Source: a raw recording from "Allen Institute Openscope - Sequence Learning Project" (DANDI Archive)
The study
Head-fixed mice on a running wheel passively watch three 2 s natural movie clips (A, B, C) while two-photon microscopy images four visual cortical areas at two depths each. Random-order sessions come before and after training on the fixed sequence A-B-C. The study asks whether cortical neurons come to predict a learned sequence, and whether this is common to several areas.

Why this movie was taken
It is one excerpt of many, not chosen for its content, from a random-order session with no earlier training on record. Awake male mouse 703100 (133 days; Cux2-CreERT2;Camk2a-tTA;Ai93) has GCaMP6f, brighter when a cell fires, in upper-layer excitatory neurons. Posteromedial visual cortex (PM), 273 µm deep, 32 min into the session. Left: fluorescence, fixed contrast. Right: same field as dF/F against each pixel's median in this clip, black 0% to white +58%; decreases are not shown. Flickering speckle is noise. 142 frames over 59.26 s, about 0.42 s apart, each averaging 4 raw frames; 1.21 µm per pixel. Motion-corrected by the authors; cropped, shrunk and smoothed. Stimuli change every 2 s from 0.8 s; grey starts at -1.2, 0.8, 8.8, 18.8, 36.8, 46.8, 50.9, 54.9, 56.9 and 58.9 s, clips otherwise. The mouse runs throughout (3 s means 29-54 cm/s).

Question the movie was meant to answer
Which cells, if any, change in brightness, when, and is there any relation to the clips, grey screen or running?

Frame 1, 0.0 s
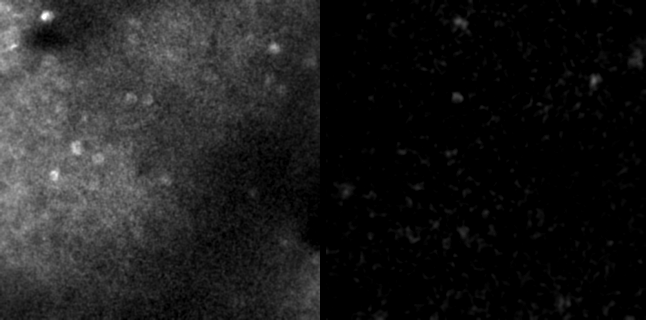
The system is a patch of layer 2/3 to upper layer 4 in posteromedial visual cortex, where excitatory pyramidal neurons combine input from primary visual cortex with feedback and running- and arousal-related signals. When one of these cells fires, calcium enters through voltage-gated channels and binds GCaMP6f, so the soma brightens within tens to hundreds of milliseconds and dims as calcium is pumped out. At 0.42 s per frame, a transient reports a burst or raised firing rate, not single spikes. The experiment probes whether such cells respond to particular clips, to grey or to running, before any sequence has been learned.

The mouse is running and the screen is grey, with another grey period due before the first clip, so activity now is not driven by a current movie. The network is mostly quiet: one ring-shaped soma, the left of an adjacent pair, is modestly above its median, and a few fainter patches may be weakly active cells or neuropil. The ring reflects GCaMP6f kept out of the nucleus. The brightest somata show little or no dF/F, so their brightness probably reflects high expression or resting calcium. Hazy neuropil surrounds the cells, and the dark zones are probably shadows of overlying vessels.

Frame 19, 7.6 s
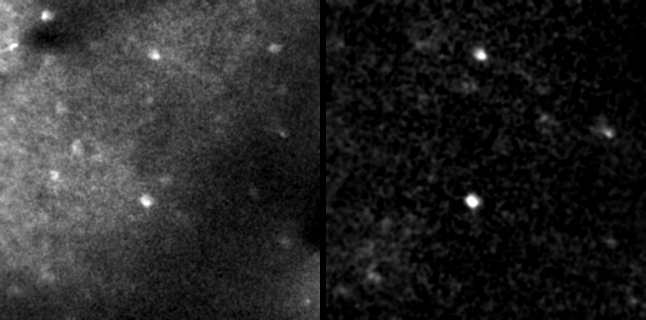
Single pyramidal cells are firing in brief, separate bursts, with different small sets active at each time rather than the population rising together. From about 1.7 s, still in grey, two upper-left somata brighten, so a movie is not needed to drive them. One has nearly faded by 3.8 s. The other, just below the vessel shadow, stays bright across clip onset at 2.8 s and only dims by 5.0 s; GCaMP6f decays within several hundred milliseconds, so it probably kept firing.

About 1 s into the first clip (A), two somata at the upper right are strongly active, then largely fade by 5.0 s. During the second clip (C) firing passes between small sets: several left and lower-left cells at 5.5–5.9 s, one lower-right cell at 6.3 s, and a left-side cell beneath the vessel shadow at 6.7 s, just before the clip ends. Now, 0.8 s into the third clip, C again, two other somata are bright and one near the right edge is weaker. The two bright cells were silent or weak at this point of the previous C, so clip features alone do not explain them; spontaneous or locomotion-modulated firing is also possible.

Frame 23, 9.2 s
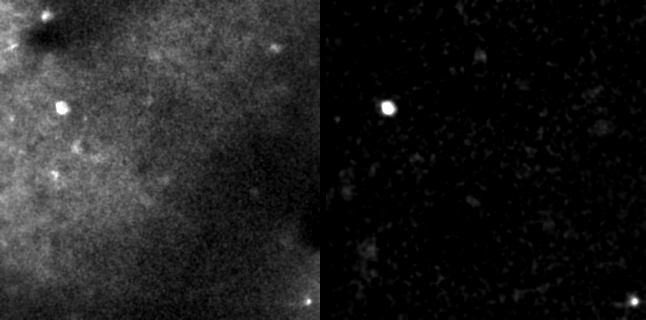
Activity passes from the two cells driven early in the third clip to a different cell near its end. The upper of the two has almost faded by 8.0 s, while the lower declines gradually until 9.2 s, probably because it began with more calcium or fired a few extra spikes.

The left-side cell beneath the vessel shadow starts to rise at 8.4 s, then fires strongly through 8.8 and 9.2 s. Because its rise precedes the switch to grey at 8.8 s, clip offset did not start it. The same cell brightened at 6.7 s, at nearly the same late point of the preceding clip, which was also C, and was weak in between. Two passes of one clip with matched timing favour tuning to its late content, although chance remains possible. At 8.8 s faint processes seem to radiate from its soma, probably dendrites loaded with calcium by back-propagating spikes.

A small body in the lower-right corner brightens strongly only at 9.2 s, making it a candidate offset response, though one occurrence cannot establish that. The neuropil also dims then, perhaps through reduced visual input, but a slight focus shift during running could do the same.

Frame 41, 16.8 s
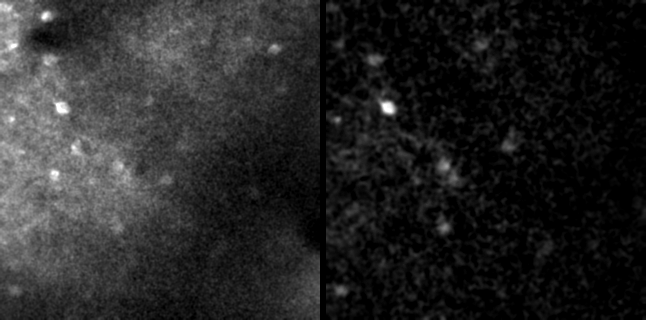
The left-side cell beneath the vessel shadow fires again, rising at 16.4 s and strong at 16.8 s, at the end of another clip C. Between these bursts its calcium cleared, leaving only a trace at 10.5 s and again at 15.6 s. It has now fired 1.6–2.0 s into all three C clips and in neither the B nor the A clip shown between, so tuning to late C content is the best explanation, with chance increasingly unlikely.

The lower-right corner cell peaks in grey, brighter at 10.5 s than at 9.2 s, then falls by 11.8 s, after clips resume; it rebounds briefly near 13.4 s before fading out. Its signal outlasts a single brief transient, so it probably kept firing, more consistent with prolonged firing than with a brief offset response.

An upper-right cell, faint at 11.8 s, is already strong at 12.6 s, late in clip B, and stays so at 13.0 s, so the switch at 12.8 s probably did not start its burst. The same cell fired early in clip A at 3.4 s, so it follows no single clip moment. At 16.4–16.8 s several other cells and the left neuropil are modestly active together; the new clip is too recent to be the clear cause.

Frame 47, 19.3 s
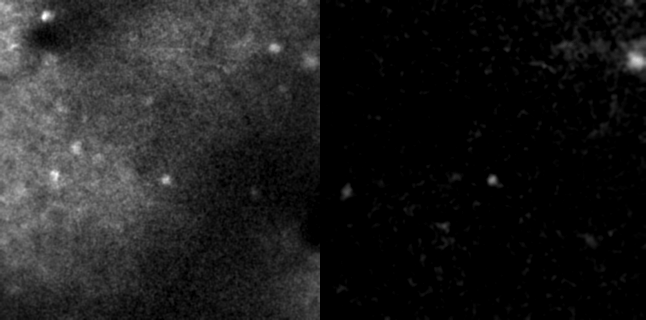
One central pyramidal cell dominates the 16.8–18.8 s clip. It rises by 17.2 s, is very strongly active at 17.7 and 18.1 s, then declines through 19.3 s. The decline starts before grey, so clip offset did not end its burst. Early clip content could have driven it, but so could spontaneous firing. At 17.7 s, faint lines converge on its soma, probably dendrites carrying calcium from back-propagating spikes. The left-side cell dims steeply by 17.7 s, so its burst ended around the clip switch.

About 0.5 s into grey, dF/F signal drops across most of the field, as at 9.2 s. The repeat strengthens the idea that neuropil loses visually driven input, although a focus shift remains possible. The drop is uneven: upper-right neuropil stays active and a soma at the right edge is strongly bright at 19.3 s, another candidate offset cell. The lower-right corner cell has not brightened at this grey onset, weakening the case for a reliable grey response.

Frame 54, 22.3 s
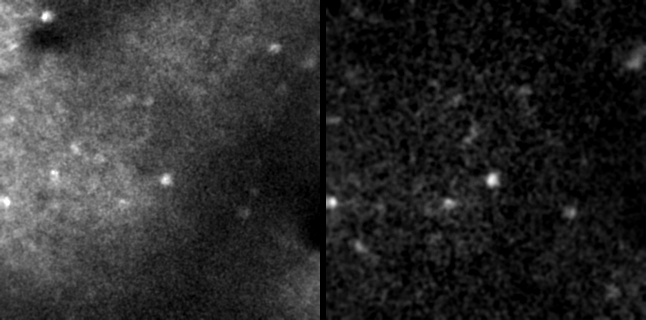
The central pyramidal cell fires a second strong burst, again early in a clip. Its calcium clears through grey, with none evident at 21.0 s, 0.2 s after clip onset; by 21.4 s it is very bright, stays so at 21.9 s and dims by 22.3 s. Both strong bursts began within the first half second or so of clip B, which favours a response to early B content. The tuning is not clean: the cell stayed quiet through the first B at 10.8 s and was moderately active early in a clip C at 15.1 s, so variable gain or some spontaneous firing must also be involved.

The right-edge cell peaks at 19.8 s, stays strong at 20.2 s and fades gradually after the movie resumes. It probably fired for much of grey, and its long tail suggests a large calcium load or some continued spiking.

The field-wide dip eases from 20.2 s and has largely reversed by about 20.6 s, so recovery begins before clip onset; restored visual drive alone may not explain it. At 22.3 s several other somata, strongest at the left edge, become active together late in the clip.

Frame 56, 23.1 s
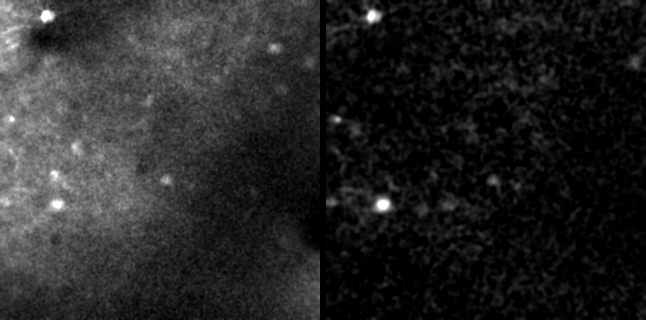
Activity passes from one small set of pyramidal cells to another around the 22.8 s switch from clip B to clip A. The left-edge cell is still strongly active at 22.7 s and much fainter by 23.1 s, while the central cell dims steadily, so both bursts have probably ended and GCaMP6f is reporting calcium clearance.

A left-side cell near the left-edge one takes over. It is barely detectable at 22.3 s, moderate at 22.7 s and very strongly active at 23.1 s, so its firing probably intensified. A soma above the vessel shadow rises in parallel. It is one of the persistently bright somata, not the cell below the shadow that fired in the opening grey, so a bright resting signal does not prevent a cell from producing a transient. Both rises are already under way at 22.7 s, so late B content or spontaneous firing is likelier to have started them than the onset of A.

Thin processes show clearly near the upper-left edge at 22.7–23.1 s, possibly calcium-loaded dendrites. The diffuse signal falls only slightly from its 22.3 s peak, so no separate dimming needs explaining.

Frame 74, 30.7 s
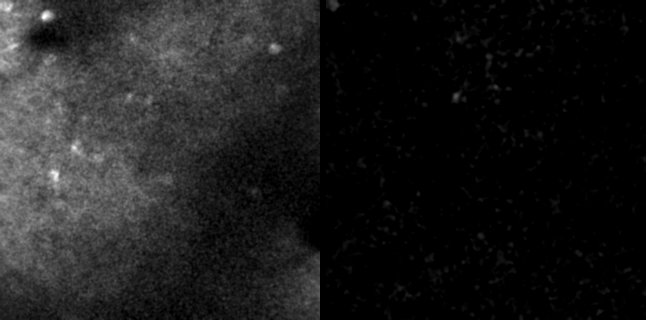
Activity keeps moving between small sets of pyramidal cells while clips run without grey. The left-side cell next to the left-edge one has nearly cleared its calcium by 24.4 s, when a cell in the upper-left corner is very strongly active, late in clip A. The corner cell stays bright to 26.1 s, then fades, and fires again more weakly at 29.8–30.3 s, late in the next A. An upper-right cell is bright by 26.5 s and peaks at 26.9 s, with faint processes radiating from its soma, probably calcium-loaded dendrites; its burst therefore began before the 26.8 s switch. Its signal is gone by 30.7 s, falling slowly enough to suggest some continued spiking.

The left-edge cell and its left-side neighbour fire together again at 28.2–28.6 s, late in clip B, as they did late in the B that ended at 22.8 s. The central cell rises from 26.5 s and is moderately active at 27.3–28.2 s, across the same B. Both repeats favour responses to B content, but neither occurred in the B at 24.8 s until its last moments, so gain varies.

The population is nearly silent at 30.7 s. Field-wide dF/F is low then and at 24.4 s, both late in clip A, so the earlier dips need not reflect grey; A's late content probably drives the neuropil weakly.

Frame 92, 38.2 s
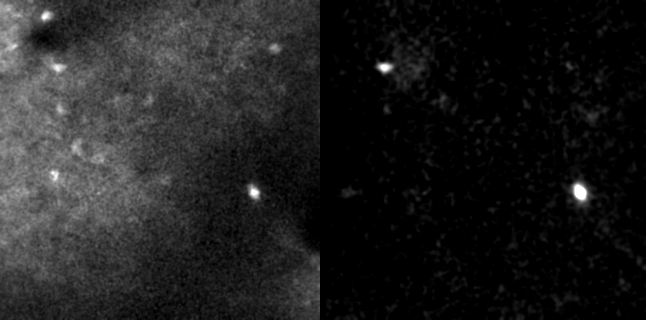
The same groups of cells are activated twice in the same order, each time during clip C, which points to a repeated visual drive rather than independent bursts. From near silence at 30.7 s, a weak set including two lower-left cells and two lower-central ones is active at 31.9 s and again at 35.7 s, each about 1 s into a C clip. A left-side cell and a lower-right cell then fire together, beginning by 32.8 s, just as the first C ends, and at 36.6–37.0 s as the second ends, with only faint signal between. The left-side cell is the one that fired at the end of all three earlier C clips, and it stayed silent through the A and B clips from 16.8 to 30.8 s, so late C content is very probably what drives it.

At 37.0 s grey is only 0.2 s old, so it probably did not start that burst. By 38.2 s the left-side cell has nearly cleared its calcium, while the lower-right cell has brightened further, so it fired on into grey; this divergence argues against a shared focus shift. The soma just below the vessel shadow, active in the opening grey, is active again from 37.8 s. It started about 0.9 s into both greys but was silent in the two greys between, as field-wide dF/F falls again.

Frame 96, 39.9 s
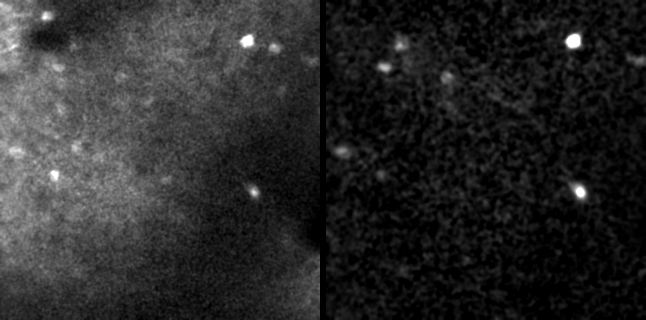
The return of the movie at 38.8 s is followed by one abrupt, strong burst and a slower recovery of the surrounding network. An upper-right pyramidal cell is silent at 39.1 s, very strongly active at 39.5 s and still so at 39.9 s. Its rise about 0.3-0.7 s into the clip fits a response to early content, though spontaneous firing remains possible.

The grey-period bursts are winding down. The soma beneath the vessel shadow stays bright through 39.1 s, then dims. The lower-right cell declines so slowly that it probably kept spiking, or held a large calcium load. A right-edge cell is already active by 38.7 s, too early to be clearly clip-driven and too late for a prompt grey-onset response.

Field-wide dF/F rises mainly by 39.5 s, this time after clip onset, which favours restored visual drive to the neuropil, although a focus shift could contribute. By 39.9 s weak signals appear in several left-side cells.

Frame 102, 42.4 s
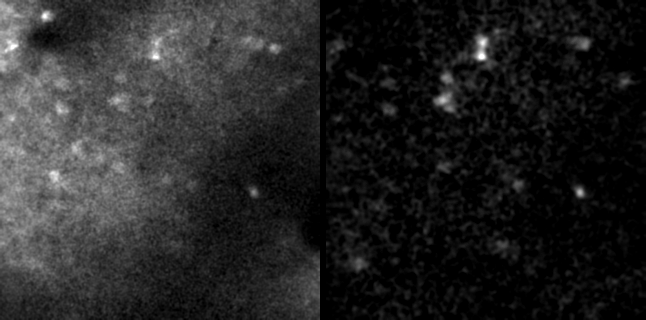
The network quietens around the 40.8 s clip switch, between two showings of clip C, then a new upper-central group becomes active. The upper-right pyramidal cell stays strongly active at 40.3 s but has lost about half its signal by 40.8 s, so its burst probably ended before the switch. The weaker signal that lingers there sits slightly to its right from 41.2 s, suggesting an adjacent cell or process rather than only slow clearance. The left-side cell, which fired strongly as five earlier C clips ended or nearly so, reaches only a weak signal at the end of this one; its drive evidently varies from pass to pass. The lower-right cell is still dimming at 42.4 s, more than 4 s after its grey-period peak, far longer than GCaMP6f decay alone, so continued spiking is likely.

Two neighbouring upper-central cells, weakly active at 40.3 s, fall near baseline by 41.2 s. They rise again at 41.6 s, and the lower one peaks at 42.0 s. At 42.4 s two closely stacked spots appear abruptly beside a curved process, perhaps a soma with a calcium-loaded dendrite or two adjacent cells. The lower upper-central cell was also active about 1.4 s into C at 36.2 s and at 40.3 s, so mid-to-late C content is a plausible drive; the stacked spots have no such consistent timing, and spontaneous firing remains possible for them.

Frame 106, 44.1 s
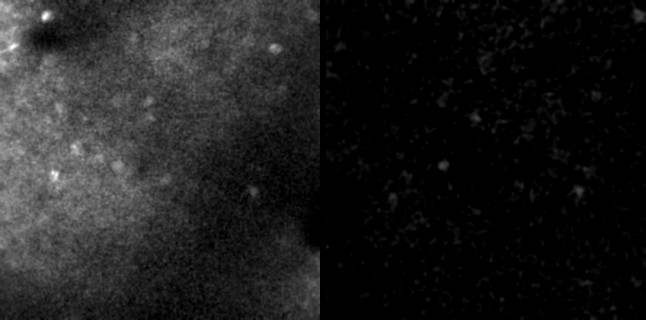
The network falls from scattered firing to near silence as clip C gives way to clip A at 42.8 s. The two stacked spots dim together by 42.9 s and are almost gone at 43.3 s, as expected for a brief GCaMP6f transient after firing stops. The two cells below them also lose their calcium, more gradually.

A cell left of centre, barely active at 42.4 s, fires abruptly at 42.9 s, then fades quickly. That frame lies at the clip switch, so its burst may have begun before the new clip could drive cortex. A left-edge cell brightens with it and is nearly gone by 43.3 s; it also flickered up at the end of C at 8.8 and 37.0 s. The left-side cell again manages only a weak signal at the end of this C.

Neuropil dF/F falls first on the left, lingers at the upper right through 43.7 s, then drops there too by 44.1 s. There is no grey and running is steady, so such dips do not require grey. They also came late in clip A at 24.4 and 30.7 s, so weak drive from A's late content is a better explanation than a focus shift.

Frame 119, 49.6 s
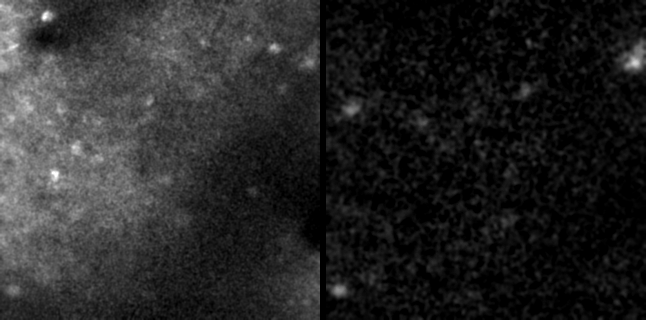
Activity moves from two cells in the last clip to strong bursts in grey. An upper-left-of-centre cell, faint at 45.0 s, fires abruptly by 45.4 s, about 0.6 s into clip A, and is still strong at 45.8 s, when a left-edge cell joins it. Both have largely cleared their calcium by 47.1 s, just into grey. The lower-right cell also fades to near baseline by then, so its prolonged firing has probably ended.

A cell left of centre fires abruptly at 47.5 s, about 0.7 s into grey, and is weak by 47.9 s, as expected for a brief burst. A right-edge cell, silent at 47.1 s, begins to rise at 47.5 s, is very strongly active at 47.9 s and remains so at 48.8 s, before fading by 49.6 s, after the movie resumes. Signal around its soma probably comes from loaded dendrites, a neighbouring cell or out-of-focus light. Activity at the same place accompanied two earlier greys, at 19.3 and 38.7 s, and it has never started rising during a clip, so a grey preference gains support.

A lower-left corner cell, weak from 47.1 s, strengthens gradually across grey and clip onset, so the clip did not start it. Field-wide dF/F is low in early grey and clearly higher at 49.6 s, consistent with restored visual drive.

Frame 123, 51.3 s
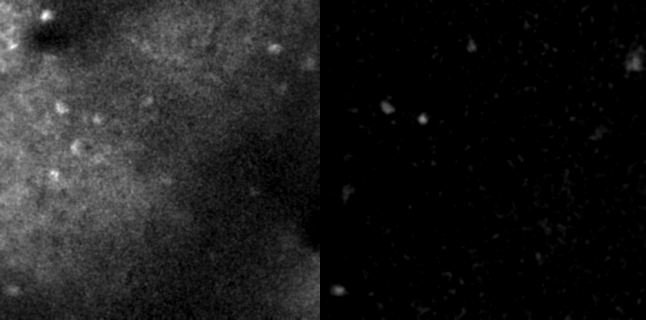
Activity passes through a chain of brief pyramidal-cell bursts within one clip C, then the field goes nearly silent in grey. A left-side cell active at 49.6 s gives way to one below it at 50.0 s, about 1.2 s into the clip, whose streaked edge may be loaded dendrites; its calcium clears over the next second. The lower cell was also weakly active about 1 s into C at 39.9 and 42.0 s. At 50.9 s the left-side cell beneath the vessel shadow fires abruptly, with the left-edge cell near the upper corner more weakly. It is the same late-C cell as before, already rising faintly at 50.4 s, so this is another end-of-C burst rather than a response to grey starting at 50.9 s. It has now fired clearly at the end of six of eight C clips and in none of the A or B clips.

By 51.3 s the left-edge cell is silent, the stronger cell is dimming and a small neighbour has brightened. Field-wide dF/F collapses 0.4 s into grey, consistent with lost visual drive; somata stand out more sharply, as expected when the surrounding neuropil dims.

The right-edge cell fades slowly throughout, with no new grey response yet. The lower-left corner cell stays active across grey, clip and grey, so this firing is not tied to the clip, although the cell also fired about 1 s into C at 16.0 and 35.7 s.

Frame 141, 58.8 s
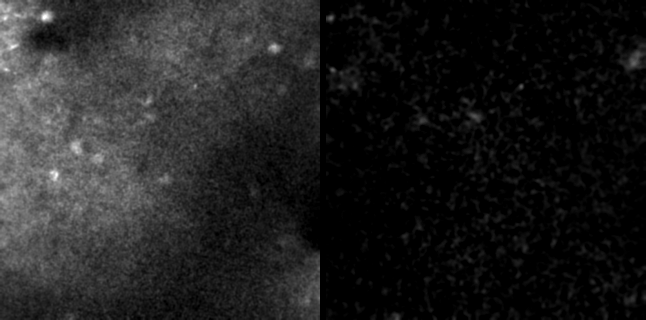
Small groups of pyramidal cells keep firing without a movie, mostly more weakly. The small neighbour that brightened at 51.3 s is very strongly active at 52.5 s, still in grey, so its burst cannot be a response to the next clip. Its calcium has largely cleared by 53.8 s, about 1 s into clip A, when a cell at the top edge and one right of centre are active; both are silent by 55.1 s. The top-edge cell also fired within the first second of clip A at 3.4–3.8 s, but not in most A clips between.

Grey then continues to the end. One lower-left cell fires at 55.5 s and a second joins it by 56.3 s; both are quiet by 57.6 s. They are not the pair that fired about 1 s into C at 31.9 and 35.7 s, and the first was also active as an earlier grey ended, at 38.7–39.1 s.

The right-edge cell holds its signal through the first grey, nearly loses it during the clip, and recovers gradually by 57.2 s, which strengthens a grey preference.

Field-wide dF/F partly recovers within grey at 52.5 s and again by 57.6–58.8 s, so lost visual drive alone cannot explain the dips.

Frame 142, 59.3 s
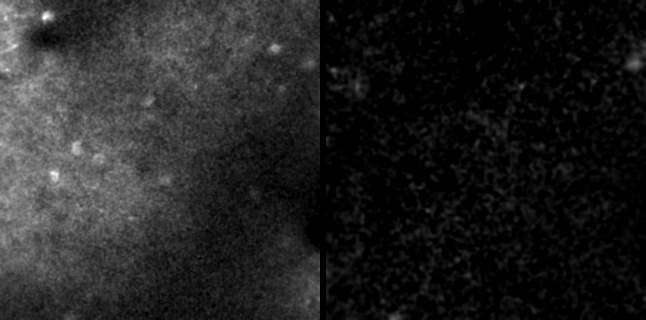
The network stays nearly silent as grey continues. Two weakly active cells near the centre lose most of their faint signal by 59.3 s, consistent with calcium clearing after a few spikes, though changes this small are close to the noise. The right-edge cell holds a moderate signal, so it probably still spikes occasionally, and a cell at the bottom border, toward the left, is beginning to brighten. A new grey period starts at 58.9 s, but it follows grey, so the steady activity says nothing about responses to a clip ending.

Over the minute, pyramidal cells fired sparsely, in brief bursts by changing small groups. The left-side cell's bursts at the end of six of eight C clips are the strongest evidence of clip-driven firing. Early-B bursts of the central cell and late-B bursts of a left-hand pair recur less reliably. The right-edge cell is the best candidate for a grey preference. Continuous running gives no stationary period for comparison, so its influence cannot be isolated.

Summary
Excitatory neurons in posteromedial cortex fire sparsely while combining visual input with feedback and running-related signals. Spiking admits calcium that GCaMP6f reports, so a soma brightens within a frame or two and dims as calcium clears; most one- and two-spike events are missed in imaging of this kind [PMC8060029]. During this minute activity passed between small groups of cells; the population never rose together. One left-side cell fired 1.6–2.0 s into clip C again and again (6.7, 8.8, 16.8, 32.8, 37.0 and 50.9 s), and only weakly at the ends of the other two C clips (40.8 and 42.9 s). A lower-right cell joined it at 32.8 and 37.0 s, brightened further in grey and was still weakly active at 44.1 s. The central cell fired in clip B (17.2–18.5, 21.4–22.3 and, less strongly, 27.3–28.2 s). A left-hand pair fired late in B (22.7–23.1 and 28.6 s). The right-edge cell rose in several greys. Diffuse neuropil signal was low in grey and also fell through clip A, while it rose during B and C.

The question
Largely answered for the clips, less so for grey, not for running. The left-side cell is the clearest case: its eight largest late-presentation signals, out of 29 presentations, are the eight C clips, and it was never driven by A or B. The central cell prefers B but missed the first B and was moderately active in one C (15.1 s). In primary visual cortex, movie responses are likewise brief episodes fixed in time whose size varies [PMC8397750]; that variation was measured across weeks, but it could describe the failures here. Other bursts, such as the upper-right cell's at 3.4, 12.6, 26.5 and 39.5 s, follow no single clip moment. The right-edge cell rose clearly in four greys (19.3, 38.7, 47.9, 57.2 s) and in none of 21 clips, but did not respond at 8.8 s and its delay varied from about 0.5 to 2 s. Neither the diffuse signal nor the number of active cells tracked running speed across 3 s averages (rank correlations near zero), but the mouse never stopped, so an effect of running itself cannot be judged.

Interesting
1. The lower-right cell's fluorescence halved in about 0.8 s after its 32.8 s burst, but took about 2.5 s after its peak near 37.8 s and more than 6 s to fade. The same cell can clear calcium quickly, so continued spiking is likely (moderate to high confidence), perhaps sustained by recurrent input or arousal; slower clearance after a larger calcium load is the alternative. Targeted electrical recording would separate these.

2. Neuropil signal follows the screen: clip identity and time within the clip explain over half of its variance. It is lowest in grey and falls through A (24.4, 30.7, 44.1 s). A recording from primary visual cortex of the same mouse shows the same pattern, and the image stays registered with no sign of defocus, so shared visual drive to axons and dendrites is the likely cause (high confidence). Partial recovery within grey (20.6, 52.5 s) remains unexplained; rebound or arousal could contribute (low confidence). Pupil traces and longer greys would test it.

3. Several somata stay bright in raw fluorescence, most with little dF/F, although the one above the vessel shadow did produce a transient at 23.1 s. High expression or raised resting calcium is plausible (moderate confidence); steady high firing is possible, and the median baseline would hide it. Lifetime calcium imaging, electrical recording, or histology for nuclear GCaMP6f would help.

